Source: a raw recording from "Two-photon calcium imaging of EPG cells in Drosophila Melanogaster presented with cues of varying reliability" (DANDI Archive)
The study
The authors image EPG neurons, the head-direction (compass) cells of the Drosophila central complex, in head-fixed females walking on an air-supported ball. A bright stripe and/or wind serves as direction cue; the study asks how cue reliability shapes the head-direction signal and how cues are combined and learned.

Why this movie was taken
One recording of many; fly 44 (60D05/GCaMP7f) with wind as the only cue, in closed loop (it moves with the fly's turns), before a block pairing stripe and wind. EPG axons tile the protocerebral bridge, which runs across the frame; each half maps the full circle of directions. GCaMP7f brightens with calcium. Top: fluorescence, mean of 12 planes. Bottom: same view, rise above each pixel's 20th percentile in this clip; leftover brain movement also shows there. 183 frames, 0 to 59.49 s, about 0.33 s apart, 3 volumes averaged per frame; motion-corrected in plane, smoothed, fixed contrast, rotated, possibly mirrored. Scale not recorded. Cumulative ball heading: 0 to -76 degrees by 4.5 s, still to 10.5 s, to -249 by 16.5 s, nearly still to 25.5 s, then intermittent turning with small reversals to -436 at 58.5 s. The clip has the most turning of three random stretches.

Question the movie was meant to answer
How is EPG activity distributed along the bridge over time, and does it change when the fly turns or stays still with wind as the only cue?

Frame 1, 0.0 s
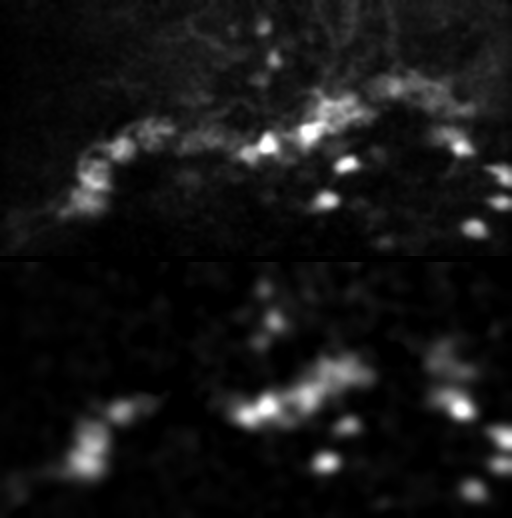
The EPG neurons are the fly's compass. Each has dendrites in one wedge of the ellipsoid body and sends an axon to a glomerulus of the protocerebral bridge, so each bridge half repeats the full circle of directions. Other work shows that recurrent excitation and broad inhibition confine activity to one bump, PEN neurons shift it as the fly turns, and ring neurons carrying sensory cues, including wind, anchor it to the world. In the bridge that bump appears twice, once per half. Here wind is the only cue, so the test is whether the bumps travel during turns and hold when the fly stops.

At this moment EPG calcium is raised around the midline, where the innermost glomeruli of both halves meet, and at the bridge's outer ends, strongly on one side and weakly on the other. The glomeruli between are visible at baseline fluorescence but show little rise. Because the inner and outer ends of each half encode neighbouring directions, this is probably one bump straddling the wrap-around point rather than several competing headings. The compact bright bodies off the bridge are probably EPG somata, also carrying calcium. One frame cannot show motion; the ball record says a turn is beginning.

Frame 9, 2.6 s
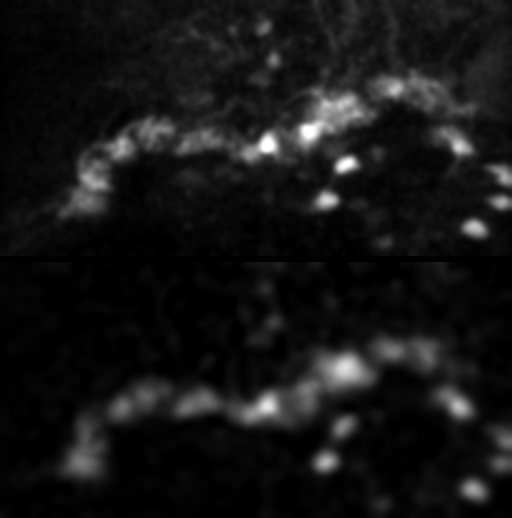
The compass signal has not yet moved cleanly to a new heading. EPG calcium reaches the middle glomeruli of both halves at about 1 s, largely withdraws from them by 2.3 s, and is back at 2.6 s, when the outer end of one half is also dimmer. The glomeruli near the midline stay active throughout. Because this spread comes and goes, it isn't a bump travelling steadily around the circle, although the ball record puts this interval inside a slow turn.

At 2.6 s nearly the whole bridge is raised, which weakens the earlier reading of one compact bump at the wrap-around point. EPG activity may be broad and poorly confined here, possibly because wind alone anchors it weakly, or the bump may be starting to shift while residual calcium and slow GCaMP7f decay keep the old glomeruli bright. Brain movement in depth, which in-plane correction cannot remove, could also contribute to such quick reversals.

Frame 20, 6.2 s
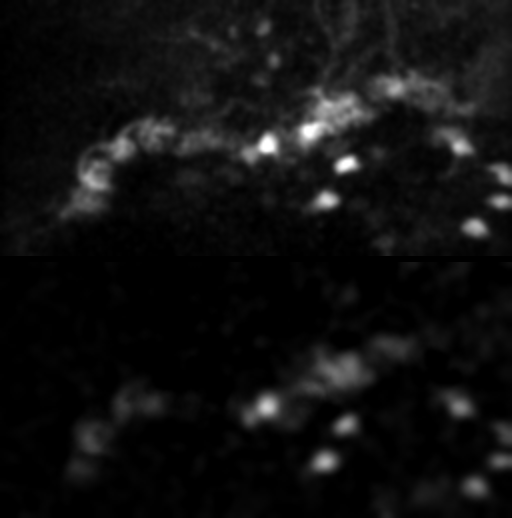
The compass signal settles into a bump, shifts a short way along the bridge and weakens as the fly stops. At about 3.3 s EPG calcium is concentrated at the midline and at both outer ends, which supports the wrap-around reading. By 4.6 s it has moved inward from the outer end in one half and outward from the midline in the other, by a little over one glomerulus. Both moves run the same way along the bridge, as expected for two copies of one heading. The ball turned only about 3 degrees between 3.0 and 4.5 s, however, so the shift comes after nearly all of the turn. Late PEN drive may have pushed it, or the bump may be settling after a brief excursion.

EPG calcium falls across most of the bridge from about 3.6 s. In other work bump amplitude rises with rotational speed (PMC9729112), so weaker self-motion drive is a likely cause, along with GCaMP7f decay. The remaining pattern isn't fixed: at 5.6 s both weak copies lie further along the bridge, and by 6.2 s they are back. The compact spot that stays bright near the midline may be a soma, so earlier notes probably overstated steady midline activity.

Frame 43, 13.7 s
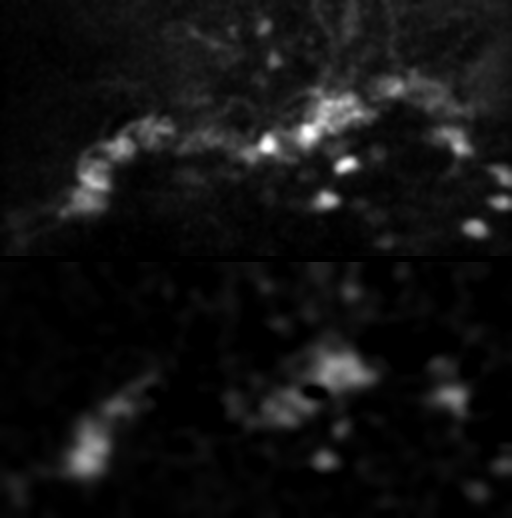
The compass bump fades while the fly stands still, returns to its old place when turning resumes, and then fails to follow the turn. By 8.8 to 9.8 s EPG calcium in the bridge is close to its baseline for this clip, which means low activity, not proven silence. The probable somata fade more slowly, perhaps because calcium clears more slowly there.

Turning restarts after 10.5 s. Call the half whose outer end was strongest at 0 s the first half. By 11.1 s the other half's inner glomeruli brighten again, part of the group that faded last, and by 11.4 s the first half's outer glomeruli join, when the ball has turned less than about 15 degrees. In earlier work the bump could also fade in a still fly and reappear at the same place, perhaps stored as subthreshold voltage (PMC5306390); here the unchanged wind direction could have helped. Renewed self-motion drive probably raised the amplitude.

By 13.7 s the ball has turned about 75 degrees since the pause, yet both copies lie within about half a glomerulus of where they returned. Some activity spreads to the midline and the other half's outer end, but the bump clearly lags the turn.

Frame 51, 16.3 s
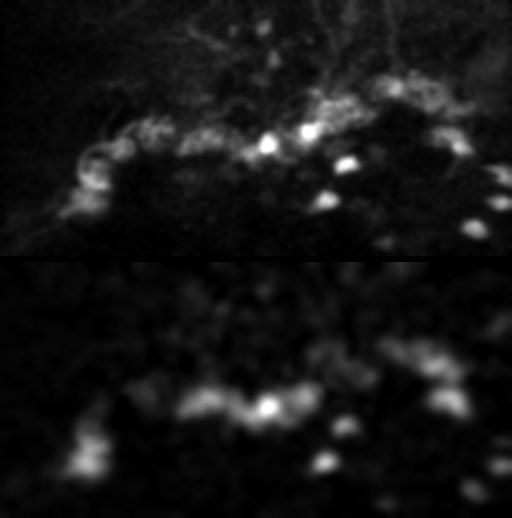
The compass bump lags the turn and then begins a blurred handover to other headings while the fly keeps turning. At 14.1 to 14.4 s EPG calcium still fills the first half's outer glomeruli and the other half's inner ones, although the ball has turned about 100 degrees since the pause. From 14.7 to 15.4 s the middle glomeruli of both halves brighten as activity also gathers at the midline. By 16.0 to 16.3 s the old groups are fading, and the first half's inner glomeruli and the other half's outer ones are active, while the first half's outer end stays lit.

New activity thus appears on both sides of the old bump, through the middle glomeruli and around the wrap-around point, so the direction of travel cannot be read. PEN input driven by the turn probably excites EPG neurons on one flank, while inhibition is slow to quiet the old group. Averaging over volumes and lingering GCaMP7f signal could blur a fast shift. The brightest midline spot may be partly a soma, but neighbouring glomeruli rise with it.

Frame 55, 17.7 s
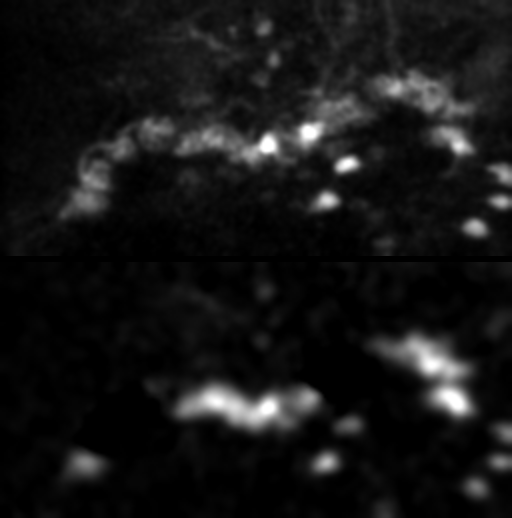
The compass signal completes its move to the far side of the circle and tightens into two strong bumps just as the fly stops turning, at about 16.5 s, so activity does not simply drop with the turn as it did after 4.5 s. EPG calcium fades in the first half's outer glomeruli and in the other half's inner-to-middle ones. It rises instead in the first half's inner glomeruli up to the midline, and in the other half's outer ones, clearly so by 17.3 to 17.7 s.

These are the glomeruli that were dark at 12.4 s. Both copies have therefore moved about half the circle, close to the 175 degrees the ball turned, but most of the change came roughly two to three seconds late and as a handover rather than smooth travel.

Recurrent excitation probably strengthens the winning glomeruli while broad inhibition silences their neighbours, which fall to their clip baseline or below. Accumulated PEN drive may finally have displaced the old bump, or wind input through ring neurons may have favoured the new place. Lingering GCaMP7f signal probably explains only part of the delay.

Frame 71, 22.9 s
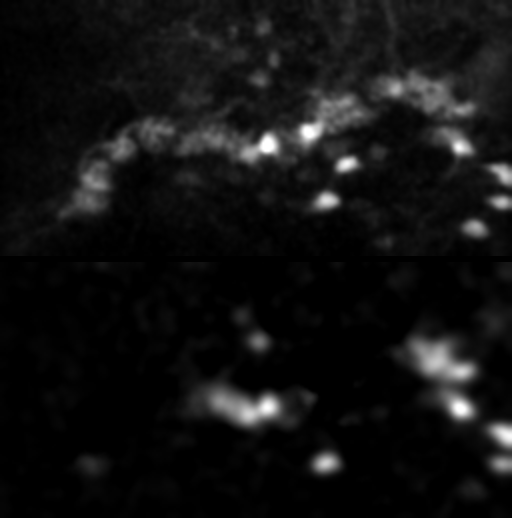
The compass bump holds its place while the fly stands nearly still. From 17.7 to 21.9 s EPG calcium stays in the first half's inner glomeruli and the other half's outer ones, with only small changes at their edges. Four seconds is probably too long for GCaMP7f decay alone, so EPG neurons are likely still firing. Recurrent excitation could sustain them, and steady wind input through ring neurons could help, but this movie cannot separate the two.

The bump also narrows. The first half's outer end fades, and the other half's innermost glomeruli weaken with some flicker. These groups encode neighbouring directions, so both copies lose the same flank, probably through broad inhibition.

By 22.9 s both copies are weaker, and what remains lies nearest the midline and the other half's outer end. Reduced self-motion drive may now be lowering the bump, but more slowly than after the 4.5 s stop, so stillness alone does not set its strength. Several probable somata stay bright or brighten, so their signal does not simply track the bridge.

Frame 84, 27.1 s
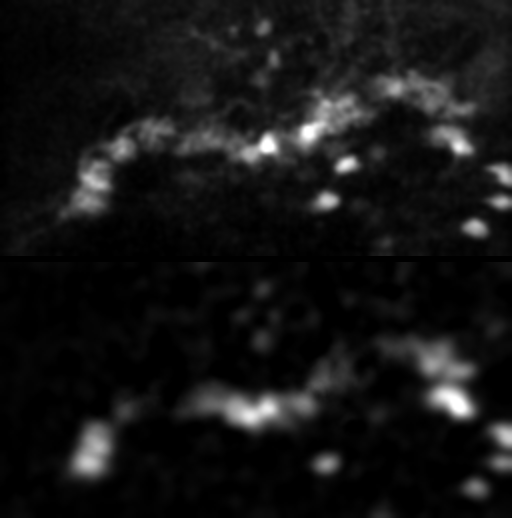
The compass bump survives the whole pause, then strengthens and begins to shift as the fly starts turning again. Through 24.2 s EPG calcium stays in the first half's inner glomeruli and the other half's outer ones. It weakens by 25.8 s with a drift of less than one glomerulus, so the heading persists for about nine seconds, too long for GCaMP7f decay alone.

Intermittent turning resumes at about 25.5 s. By 26.5 s both copies are brighter and reach into middle glomeruli, probably because self-motion drive raises EPG activity before inhibition confines it. By 27.1 s the first half's activity concentrates nearer the midline and appears strongly at its outer end, while the other half gains weak activity in its inner glomeruli. Both copies thus wrap around together, running from the first half's outer end toward the midline and on outward through the other half; call this direction onward.

The shift is about one and a half glomeruli, or 70 degrees, while the ball has turned only about 18. PEN input probably contributes, but the bump outruns the turn. The old glomeruli remain active, so its centre is uncertain.

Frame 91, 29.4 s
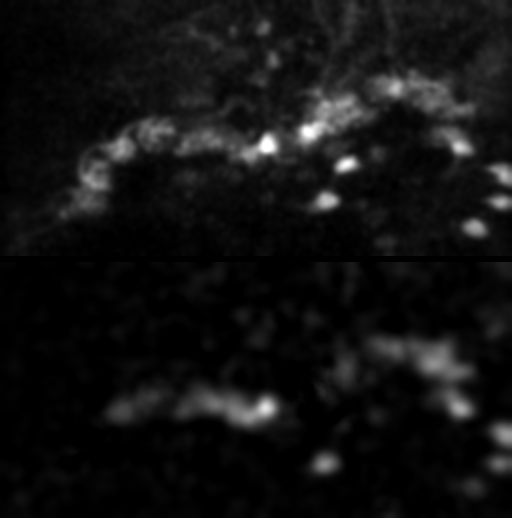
The compass bump first continues its onward shift, then moves back within about a second. Up to 27.8 s, EPG calcium tightens toward the midline in the first half and strengthens in the other half's innermost glomeruli, while the first half's outer end stays active. This extends the wrap-around begun at 27.1 s.

From 28.1 s the first half's middle glomeruli brighten as its outer end fades, and that end is near baseline by 29.1 s. The other half loses its innermost activity and gains some in its middle glomeruli, while its outermost group weakens. Both copies therefore move back the same way along the bridge, and the onward shift fails to hold.

The ball stays within a few degrees between 27.0 and 30.0 s, so a lasting reversal of the fly is not the cause, although a quick turn and return could be missed. A pull from wind-driven ring neurons, or drift of a weakly confined bump, is more likely. Both copies end dimmer and broader, so the heading is probably less sharply defined. The persistent midline spot may be partly a soma.

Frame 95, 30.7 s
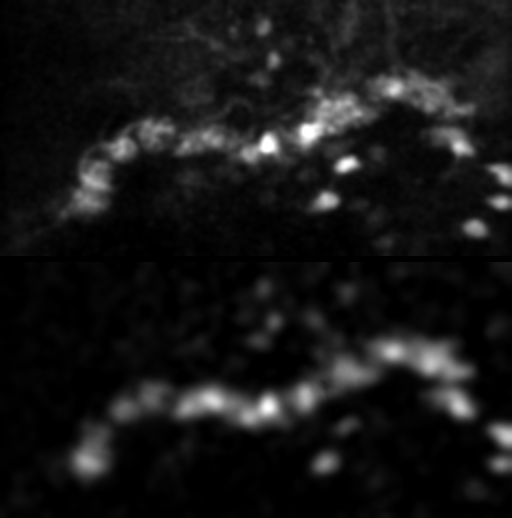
The compass signal strengthens but loses its focus, spreading from two bumps over nearly the whole bridge. EPG calcium first rises in the other half's inner glomeruli at 29.7 to 30.1 s, with a faint rise at the first half's outer end. By 30.4 s that outer end and the other half's innermost group are both strong. This is the pairing seen at 27.1 s, so part of the activity lies on the onward side again. The old glomeruli do not fall silent, and at 30.7 s the middle glomeruli of both halves brighten too.

The heading is therefore poorly defined, much as at 2.6 s. The ball turns only about 18 degrees, one way, between 30.0 and 31.5 s, so turning alone hardly explains so wide a spread. Inhibition may be failing to pick one winner under wind alone, while GCaMP7f decay preserves some older positions. Several probable somata dim and recover together with the other half's outermost glomeruli, so brain movement probably exaggerates part of the rise there, but hardly explains the bridge-wide spread.

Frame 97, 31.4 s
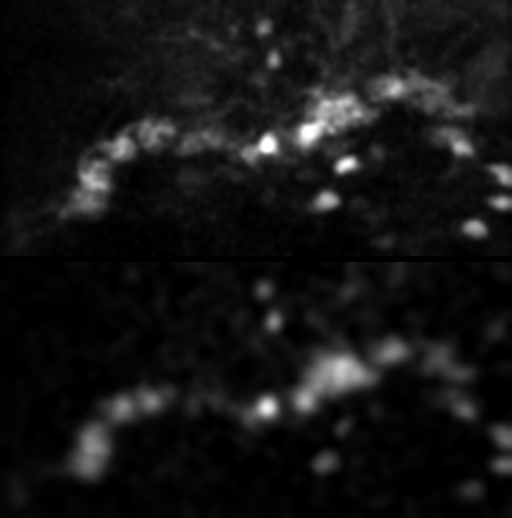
The compass signal resolves from the bridge-wide spread into two separate bumps at a new heading. EPG calcium drops in the old places, the first half's inner glomeruli and the other half's outer ones. It builds in the other half's inner glomeruli and holds in the first half's outer-to-middle ones. At 31.1 s old and new groups overlap; by 31.4 s the first half's inner group is nearly at baseline. Both copies have changed together.

The bump now lies about half the circle from its place during the pause, although the ball has turned only about 40 degrees since then. The route is unclear: activity passed through the middle glomeruli as well as around the wrap-around point, so this may be a jump rather than completed onward travel.

The 30.7 s spread now looks more like a handover than a failure to pick one winner. PEN input may have helped raise the new glomeruli, and broad inhibition probably silenced the old. The rapid fall also shows that GCaMP7f decay does not hold old positions bright for long.

The midline spot stays bright as neighbouring glomeruli fade, strengthening the soma reading. Probable somata near the other half's outer end also dim, so movement may exaggerate the loss there.

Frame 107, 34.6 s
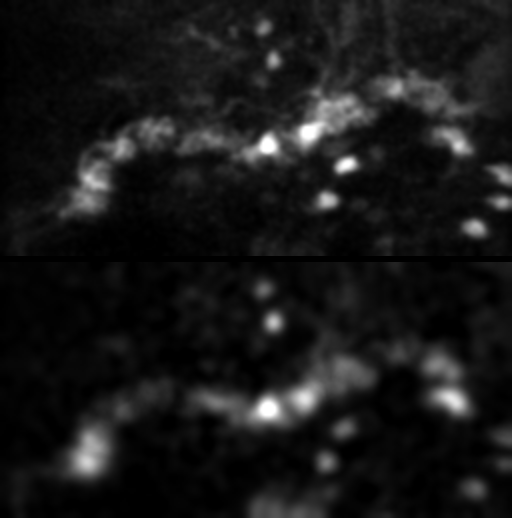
The compass bump leaves the heading it reached at 31.4 s and ends straddling the wrap-around point again. It holds until 32.0 s, with EPG calcium in the other half's inner glomeruli and the first half's outer-to-middle ones. From 32.4 s the other half's outer end rises, and at 32.7 s both copies briefly lean about one glomerulus back toward the midline and outer ends. They return by 33.7 s, and by 34.6 s activity gathers around the midline and at both outer ends as most middle glomeruli dim. The 31.4 s heading was therefore short-lived.

The end pattern fits a short move back. The ball reverses by only about 3 degrees between 31.5 and 34.5 s, so a reversal cannot account for it; a wind-driven pull through ring neurons, or an unstable bump, could. At 34.0 s the other half's middle-to-outer glomeruli and the first half's inner ones are also raised, so the bump is broad as it moves.

A diffuse off-bridge patch appears at 33.0 and 34.6 s, just when the midline brightens, so brain movement may exaggerate that rise. The other half's outer end is already strong at 34.0 s with little of it, so the change there is probably neural.

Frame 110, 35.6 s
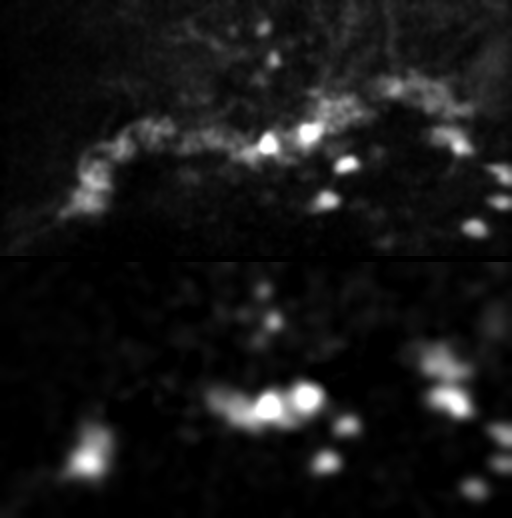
The compass bump sharpens at the wrap-around point instead of travelling on. By 35.0 s EPG calcium has dropped in the other half's inner glomeruli beyond the midline, and the first half's outer-end activity has shrunk toward the tip. Meanwhile the first half's inner glomeruli and the other half's outer ones strengthen. Both copies therefore lean back toward the heading held at 17 to 27 s, which favours the short backward move at 34.6 s.

By 35.6 s the opposite flank retreats too, leaving activity around the midline and at both outer ends, with the middle glomeruli dark. Broad inhibition probably trims the flanks while recurrent excitation sustains the centre. The ball meanwhile turns about 14 degrees onward, so a reversal is unlikely. The bump now sits about 75 degrees beyond its place during the pause, much nearer the ball's 50 degrees than at 31.4 s, so wind input through ring neurons may be correcting an overshoot.

The off-bridge patch fades by 35.3 to 35.6 s while midline activity stays strong, so movement explains less of the earlier midline rise than I suggested. The round spot just beyond the midline brightens with the first half's outer tip, its partner for this heading, so it may be the innermost glomerulus rather than a soma.

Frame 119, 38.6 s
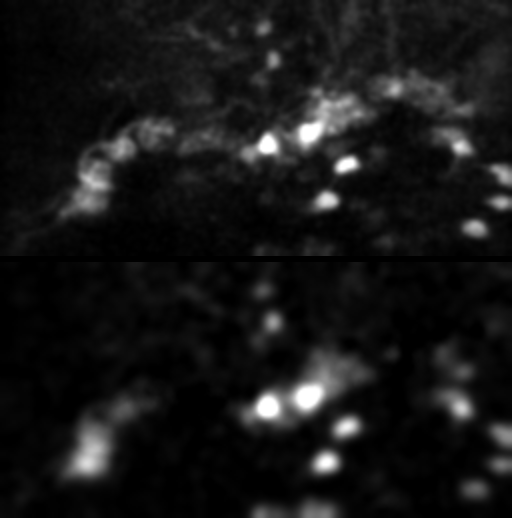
The compass bump leans back briefly, then shifts onward, but not as far as the heading seen at 31.4 s. By 36.6 s EPG calcium drops in the first half's outer end but holds in its inner glomeruli and in the other half's outer ones, a small backward lean like that at 35.0 s. At 37.3 to 37.6 s weak activity spreads through the middle glomeruli of both halves. The old groups then fade, while the first half's outer end strengthens and extends inward and the other half's inner glomeruli brighten, clearest at 38.6 s. Both copies thus move the same way, wrapping around, by a little over one glomerulus.

The faint spread again precedes a new position, which supports the handover reading from 31.4 s. The ball turns about 19 degrees onward between 37.5 and 39.0 s, so PEN input probably drives the shift, with inhibition then clearing the old flank. An off-bridge patch persists from 36.6 s through both patterns, so brain movement alone hardly explains the switch.

The two round midline spots stay bright as glomeruli beside them change. They are near the display limit, so their steadiness only weakly favours somata.

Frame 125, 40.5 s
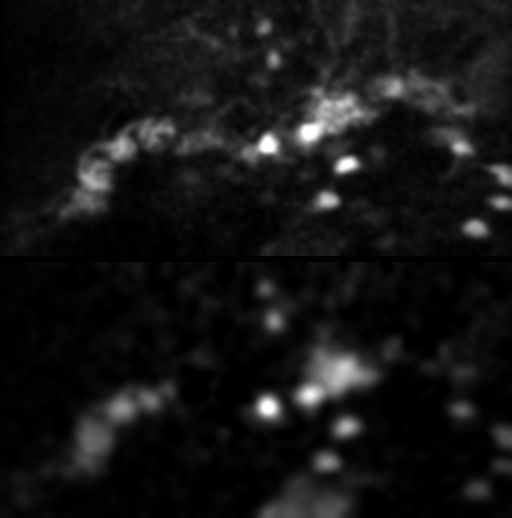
The compass bump continues its onward shift and settles at a heading like that of 31.4 s, this time with less left behind. In the first half, EPG calcium drains from the outer tip while the glomeruli further inward brighten, so that by 40.5 s activity reaches the middle of that half. In the other half, the inner glomeruli beyond the midline strengthen, mostly by 39.2 s, and the outer end fades despite a brief return at 39.6 s. Both copies move the same way along the bridge.

Unlike at 37.3 s, the bump advances without a faint bridge-wide spread, as a small step between neighbouring glomeruli should. It moves about 40 degrees while the ball turns about 27 in the same period, so onward PEN drive probably pushes it, while broad inhibition clears the trailing flank.

The round spot just beyond the midline dims, recovers and dims again as the first half's outer tip drains, so it may be the innermost glomerulus losing the trailing flank, or a soma. An off-bridge patch grows, so brain movement may add to the flicker, but hardly to matched shifts in both halves.

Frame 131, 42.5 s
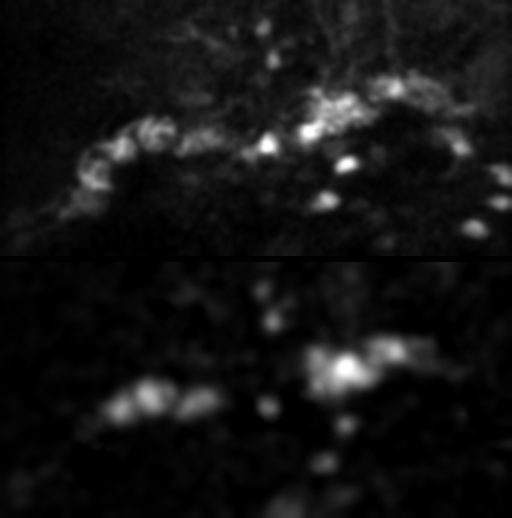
The compass bump travels further along the bridge in the onward direction, past the heading reached at 40.5 s, in a smooth advance between neighbouring glomeruli. In the first half, EPG calcium fades from the outer glomeruli, mostly by 41.8 s, and builds further inward, filling the next inner glomerulus by 42.5 s. In the other half, the inner glomeruli stay strong while activity extends into the middle ones, with a brief false start at 40.9 s and steady growth from 41.5 s.

So 40.5 s was a stage of this travel, not a settled heading. Onward PEN drive probably excites the leading flank while broad inhibition clears the trailing one, although the other half's copy mostly widens.

The round midline spots dim as the bump leaves. They may be somata of EPG neurons tuned to the trailing heading, but the off-bridge patch shrinks too, so brain movement could contribute. It hardly explains the matched shift in both halves.

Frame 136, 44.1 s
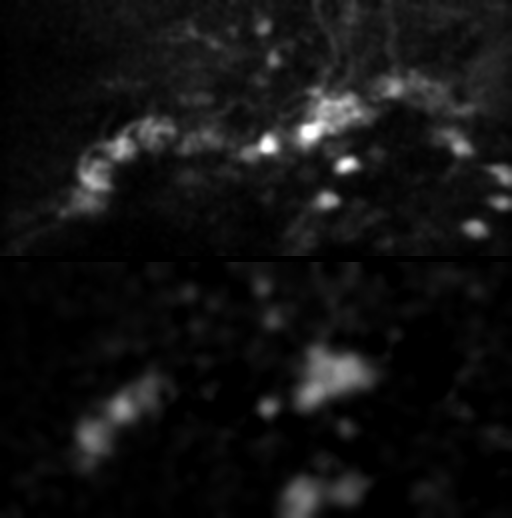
The compass bump stops advancing and moves back toward its heading of about 39 to 40 s, so the onward travel at 42.5 s was not held. At 42.8 s both copies are still in place. By 43.1 s EPG calcium has dropped sharply in the other half's middle glomeruli and in the first half's innermost active glomerulus, while an outer glomerulus of the first half lights up. By 43.8 s the leading flank is near baseline in both halves. Both copies therefore step back the same way along the bridge, and weaken.

The step back is about one glomerulus, yet the ball keeps turning slowly onward, by about 17 degrees between 42.0 and 45.0 s. A lasting reversal is therefore not the cause, though a brief one between samples is possible. Wind input through ring neurons may pull the bump back toward a preferred offset, and reduced self-motion drive may explain the lower amplitude.

The round spot just beyond the midline reappears at 43.5 s, while the other midline spot barely changes. That fits a soma or innermost glomerulus tuned to the regained heading. The off-bridge patch has also grown, so brain movement may contribute there, but it hardly explains the matched shift.

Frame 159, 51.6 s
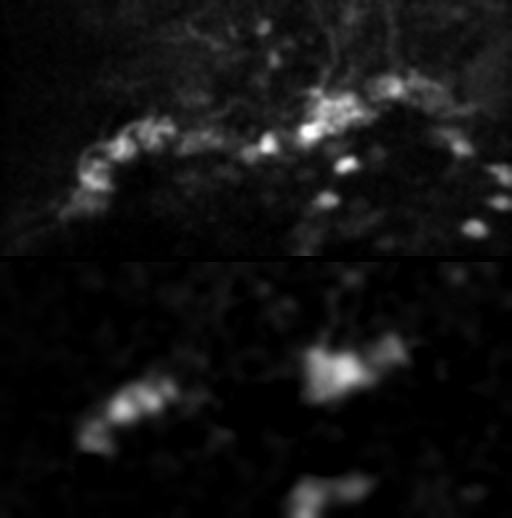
The compass bump steps back slightly, advances onward again, and then holds a heading close to that of 41 to 42 s. At 45.1 to 45.4 s EPG calcium in the first half leans toward the outer glomeruli. By 46.7 s it has moved inward, while the other half's inner glomeruli strengthen and activity reaches the next middle one. Both copies are furthest along at 47.7 to 48.0 s, then stay within about half a glomerulus to 51.6 s.

The advance, about 45 degrees, falls within the 1.5 s in which the ball turns 30 degrees onward, so PEN drive is a likely cause. The ball then stays within about 3 degrees from 46.5 to 49.5 s, and the bump holds with it, probably through recurrent excitation, perhaps helped by steady wind input, while broad inhibition keeps the remaining glomeruli low. Unlike the stop after 4.5 s, this one leaves the bump clear. Between 49.5 and 51.0 s the ball turns another 23 degrees and the bump does not follow, so the compass again lags.

The earlier slight step back came without a recorded reversal, as at 43.1 s.

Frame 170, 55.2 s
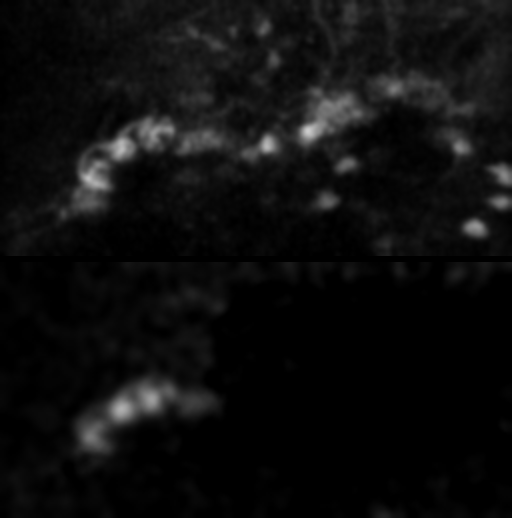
The compass bump advances onward again, holds there for about a second, then moves back toward its 51.6 s heading. By 53.0 s EPG calcium in the first half has drained from the outer glomeruli and filled the next inner one, while in the other half it has extended well into the middle glomeruli. Both copies stay there to about 53.9 s. By 54.6 s the first half's outer glomeruli are bright again, and the leading flank has faded in both halves.

The ball turns about 22 degrees onward from 51.0 to 52.5 s, then reverses by about 35 degrees by 54.0 s, the largest reversal so far. Onward and then opposing PEN drive therefore probably caused the advance and the return, and the sizes roughly match.

At 55.2 s the first half keeps its bump. The other half's apparent loss is probably not neural silencing: it ends at a straight edge that cuts across tissue, and nearby probable somata dim too, suggesting an imaging fault or a shadow. The two copies cannot be compared at this moment.

